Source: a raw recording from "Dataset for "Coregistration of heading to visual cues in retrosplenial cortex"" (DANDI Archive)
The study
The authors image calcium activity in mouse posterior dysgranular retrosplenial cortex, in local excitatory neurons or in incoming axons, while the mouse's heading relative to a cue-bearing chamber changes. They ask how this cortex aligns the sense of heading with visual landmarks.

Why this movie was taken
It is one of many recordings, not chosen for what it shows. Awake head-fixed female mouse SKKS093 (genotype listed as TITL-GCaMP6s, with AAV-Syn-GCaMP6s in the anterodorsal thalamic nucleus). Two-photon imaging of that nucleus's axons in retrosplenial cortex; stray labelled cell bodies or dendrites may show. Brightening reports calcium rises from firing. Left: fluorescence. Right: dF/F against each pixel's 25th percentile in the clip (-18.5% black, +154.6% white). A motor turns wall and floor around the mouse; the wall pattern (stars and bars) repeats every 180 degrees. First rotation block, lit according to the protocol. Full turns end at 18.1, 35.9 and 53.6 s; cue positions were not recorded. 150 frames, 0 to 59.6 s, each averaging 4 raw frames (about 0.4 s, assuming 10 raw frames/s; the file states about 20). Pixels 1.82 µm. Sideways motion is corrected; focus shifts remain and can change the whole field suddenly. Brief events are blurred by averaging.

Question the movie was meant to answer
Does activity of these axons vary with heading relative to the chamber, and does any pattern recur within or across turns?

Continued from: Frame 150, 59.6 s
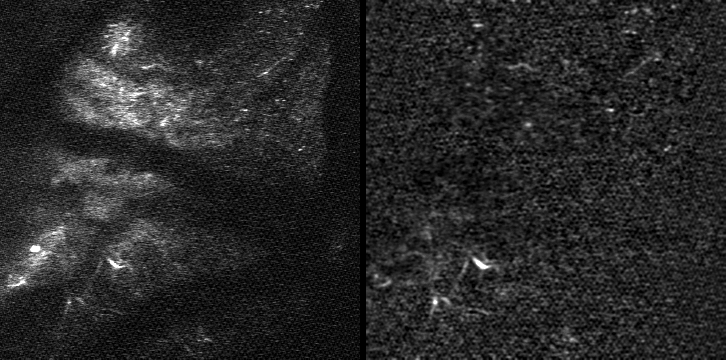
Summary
Axons from the anterodorsal thalamic nucleus bring a head-direction signal into retrosplenial cortex. With the head fixed, vision probably has to drive any rotation-related change. GCaMP6s turns each axon's spiking into a smoothed calcium signal, largest at boutons.

Activity was sparse, with different axons lighting at different times. A pair of processes in the dense patch flared at 4.0-6.4 s. A branched set lit at 7.2 s, and its main branch lit again near 18 s. A curved lower-patch segment was raised from 20.0 to about 25 s, then the field was quiet until about 27.6 s. Many fibres lit together at 39.6-41.6 s, the most widespread event. Bursts followed in an oblique lower-patch fibre (42.4-44.8 s), a lower-patch fork (47-50 s), a long dense-patch process (50.4-54 s) and an angled fibre below the lower patch (from 54.4 s). The curved segment was bright again at 58.0-59.6 s. Many of these declines took 1-3 s, as expected once spiking slows.

Focus changes complicated this, most clearly at 31.6-32.0 s and near 44 s. They probably contributed at 14.4 s, but the tissue's fine detail was steady at 7.2 and 40.4 s, so those sets were mostly firing.

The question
Partly: axon activity changes during rotation, and several axons recur, but heading dependence is not established. The best candidate is a straight process in the dense patch, active at 21.2, 39.6 and 57.6 s, within about 20 degrees of one heading in three successive turns. It was absent at that heading in the first turn and instead flared at 10.8 s, about 207 degrees before its 21.2 s peak. The curved lower-patch segment is a weaker candidate: it was active at overlapping headings in the second and fourth turns only. Other recurring axons were inconsistent. The long dense-patch process returned after roughly 220 degrees, the thick process after about 210 degrees, and a far-margin process was active at headings about 355, 70 and 315 degrees. The forks at 28.8 and 48.0 s are different fibres, as are the oblique segments at 33.2 and 42.8 s. Across the whole field, activity was not reliably more alike at matching headings in different turns, or at headings 180 degrees apart, than expected by chance. Three turns are too few to exclude weak tuning.

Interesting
1. Two axons repeated in the same order with about the same spacing. The thick process and then the straight process lit at 7.6 and 10.8 s, and again at 18.0 and 21.2 s, both shifted by about 210 degrees. In other work, pairs of thalamic head-direction cells keep their angular offset when a cue is rotated [PMC10932540], and the head-direction network can drift when landmarks are absent [PMC10060160]. These axons may therefore follow an internal heading that slipped relative to the chamber, but the order was not repeated in the third turn and chance is possible. Confidence is low. Decoding heading from many identified axons over many turns would test it.

2. Active periods differ in length: about 2 s for the pair at 4.0 s, about 5 s for the curved segment. This could reflect narrow and broad tuning, or different spiking durations unrelated to heading. Confidence is low to moderate. Deconvolved activity at different rotation speeds would show whether width follows angle or time.

3. A bouton-like spot at the angled fibre's bend stays bright at 59.6 s after its shaft dims. Boutons may admit or retain more calcium than the shaft, or the shaft may have left focus. Confidence is low. Fast volumetric imaging of bouton and shaft, with a calcium-insensitive label to report focus, could separate these.

